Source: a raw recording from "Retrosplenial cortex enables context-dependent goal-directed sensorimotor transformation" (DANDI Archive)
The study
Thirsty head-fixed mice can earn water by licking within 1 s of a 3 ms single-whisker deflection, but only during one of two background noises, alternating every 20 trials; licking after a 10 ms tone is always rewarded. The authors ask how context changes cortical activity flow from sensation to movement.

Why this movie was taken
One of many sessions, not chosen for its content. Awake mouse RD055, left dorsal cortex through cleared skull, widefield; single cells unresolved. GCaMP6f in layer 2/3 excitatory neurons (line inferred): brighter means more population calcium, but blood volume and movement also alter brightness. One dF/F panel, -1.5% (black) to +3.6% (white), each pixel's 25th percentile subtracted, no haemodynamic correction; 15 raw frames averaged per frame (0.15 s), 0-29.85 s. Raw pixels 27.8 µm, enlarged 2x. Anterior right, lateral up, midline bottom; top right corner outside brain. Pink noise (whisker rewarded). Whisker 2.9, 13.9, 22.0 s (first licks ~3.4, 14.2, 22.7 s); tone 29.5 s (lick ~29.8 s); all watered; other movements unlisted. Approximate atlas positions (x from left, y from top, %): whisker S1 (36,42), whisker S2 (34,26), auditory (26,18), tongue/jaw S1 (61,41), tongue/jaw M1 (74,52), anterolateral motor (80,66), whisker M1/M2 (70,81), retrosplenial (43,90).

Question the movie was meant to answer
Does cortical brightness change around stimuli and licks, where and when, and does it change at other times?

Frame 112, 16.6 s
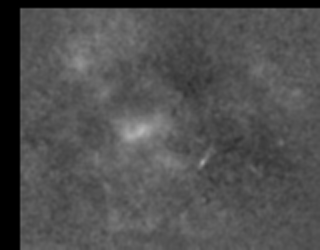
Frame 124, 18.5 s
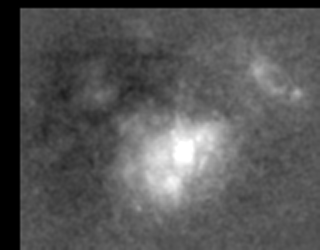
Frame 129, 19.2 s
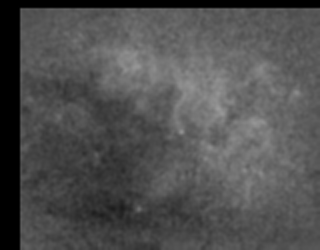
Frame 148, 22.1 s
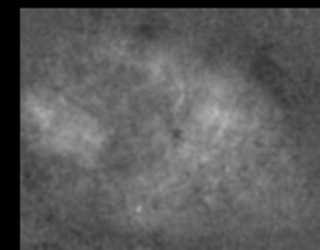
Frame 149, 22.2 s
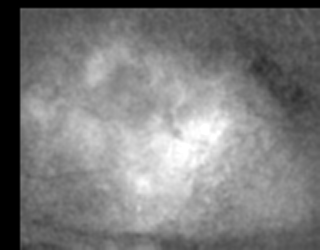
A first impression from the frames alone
The very strong 18.5 s limb burst is not followed by the dark-vessel response seen after drinking trials. Seen: limb firing in trials 1 and 3 is followed one to two seconds later by a strikingly dark branching vessel (5.1-6.5 s and 23.9-24.6 s). After the 18.5 s burst, which reaches the display ceiling, sampled frames at 19.2, 19.5 and 20.4 s show no such vessel, only mild diffuse darkening. The notes attribute the vessel darkening to local activity. Established: dilation follows integrated local activity but also arousal and orofacial movement. Inference: darkening may depend on burst duration, or on licking, drinking and arousal rather than on layer 2/3 limb firing.

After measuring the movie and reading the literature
Brief limb-cortex flash leaves nearby vessel unchanged
A bright half-second flash over limb cortex was not followed by the vessel darkening seen in 5 of 5 licking episodes of the same mouse, but because the flash was both short and without recorded licking, we cannot say which of the two explains it.

What is not settled comes first: whether short duration or absence of licking kept the vessel unchanged. These clips cannot separate them, since all 5 bursts near licks lasted over a second and only 1 of 13 without licks did.

What is seen is firm. At 18.45 s, with no listed stimulus or lick, presumed limb cortex flashes for 0.45 s. The vessel at its lateral edge does not darken: its contrast against its surround stays at 0.14-0.38% in every frame to 21.9 s. The same measure finds the visible cases, falling 1.1% after trials 1 and 3 and 0.7% after trial 2, which the first reader missed. Displaced masks give far smaller drops than trials 1-3. The flash matches trials in peak, but is less than half as long.

I pooled 18 bursts from this clip and one other from the same mouse. A drop above 0.2 followed 0 of 8 bursts of 0.6 s or less and 6 of 10 longer ones. That favours duration, and integrated signal still predicts the drop among 13 no-lick bursts (rho 0.70). However, 5 of those 6 were near licks: among long bursts it is 5 of 5 with licks and 1 of 5 without. A lick term raises explained variance from 0.53 to 0.81, and within lick bursts the integral explains nothing. For 18.45 s, the integral predicts 0.04, licking alone 0.01; observed -0.02. The first reader's refutation, an integral model that already predicts near zero, is met, yet it does not discriminate.

Licking is not strictly required: a burst at 7.8 s in the second clip, with no listed lick, dropped 0.60, and a full dark tree followed the next burst. Unlisted licks or movements may explain it. A midline vessel signal tracks darkening overall but not in no-lick bursts (rho 0.27), so it gives no clean movement test.

That darkening is blood is inferred, from its branching form and lag, a similar pattern in a calcium-insensitive GFP mouse, and published GFP work (PMC12119086). Calcium and blood mix in this light, so a weak dilation could be masked.

The source paper, in the text read, neither corrects nor describes this. The nearest paper opened, PMC8802326, establishes movement- and duration-graded vascular responses but reports robust dilation to brief twitches, a tension here. What is left is a small case in one mouse: brief no-lick limb bursts without visible vessel darkening. I claim nothing about other mice.

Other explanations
1. Licking/drinking, or the movement and arousal with it, is the larger driver (about 50%). For: 5 of 5 lick bursts against 1 of 13; lick term adds to integral; trial 1 (integral 2.31) drops 0.67 while no-lick bursts at 3.3 and 5.7 s in rec_16214800 (2.52, 2.50) give 0.17 and -0.05. Against strict necessity: the 7.8 s burst there, no listed lick, drops 0.60 and is followed by a visible dark tree after 9.15 s. Unlisted licks cannot be excluded. GFP mouse PB201 also has plotted drops without a listed lick.
2. Duration/integral alone (about 25%). For: the correlations above persist without licks. Against: the lick term; within the 5 lick bursts the integral explains nothing (R2 0.00); width in no-lick bursts is not significant when measured on the vessel's own surround (rho 0.31, p 0.31).
3. Movement/vascular state read from the midline vessel. For: 0.07 at 18.45 s against 1.41-2.18 in trials; cross-clip fits r 0.80-0.85. Against: in no-lick bursts it does not predict the drop (rho 0.27, p 0.36), and the proxy is itself a vessel signal.
4. Spatial mismatch: burst centred medially at (56%,63%), vessel near tongue-jaw S1; surround rise 0.94 against 1.75-2.25. For: surround integral gives no-lick rho 0.78. Against: the 8.55 s burst gave 1.57 and only 0.17. Likely contributor.
5. Motion/focus or display artefact: unlikely; the trees branch, lag 1.5-2 s and pass the placement control. Some specks do show movement.

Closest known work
Nearest: PMC8802326 (opened), awake head-fixed mice: vascular response grows with movement duration and movement drives it (same); but brief twitches and 0.5-2 s whisking give robust dilation (differs). Left as new: only that one mouse's short, no-lick limb calcium bursts lacked visible pial darkening.
PMC7556878 (opened): altering pyramidal excitability alone has little effect on arterial dilation; compatible with rival 1, different method.
PMC4922613 (opened): local + global haemodynamics, global follows pupil; visual cortex, reflectance.
PMC12119086 (opened): GFP brightness follows vessel calibre, complex relation to behaviour; visuomotor task.
PMC9780254 (opened): arteriole response to 5 v 30 s stimulation; longer scale.

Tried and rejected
Hidden dark vessel in unsampled frames: none. Clipping, duplicates: rejected. Duration alone: demoted after the lick-split. Strict need for a listed lick: contradicted by 1 of 13 no-lick bursts. Peak amplitude as driver: weaker (rho 0.53).
Measurements against my reading: lick term; lick-only integral R2 0.00; 4 of 5 wide no-lick bursts without a clear drop; surround-based width rho 0.31; 9.15 s burst, integral 4.04, mean drop only 0.13, starting from an already dark vessel; limb model over-predicts (-0.06 v 0.15); midline proxy fails in no-lick bursts.
Could processing make it? Averaging 15 frames (0.15 s) cannot hide a change lasting seconds; the percentile subtraction is a constant offset that cancels in drops; light through skull mixes calcium and blood, so a weak dilation could be masked by calcium brightness. The 30 s excerpts limit events. Black clipping affects only frames around 46-50.
ROI came from the burst; a fixed disc gave the same pattern. Masks in RD044, PB201, PB194 were chosen on post-lick drops, so only presence is used. The rec_16214800 mask best shift was 1 px. First registration script failed.

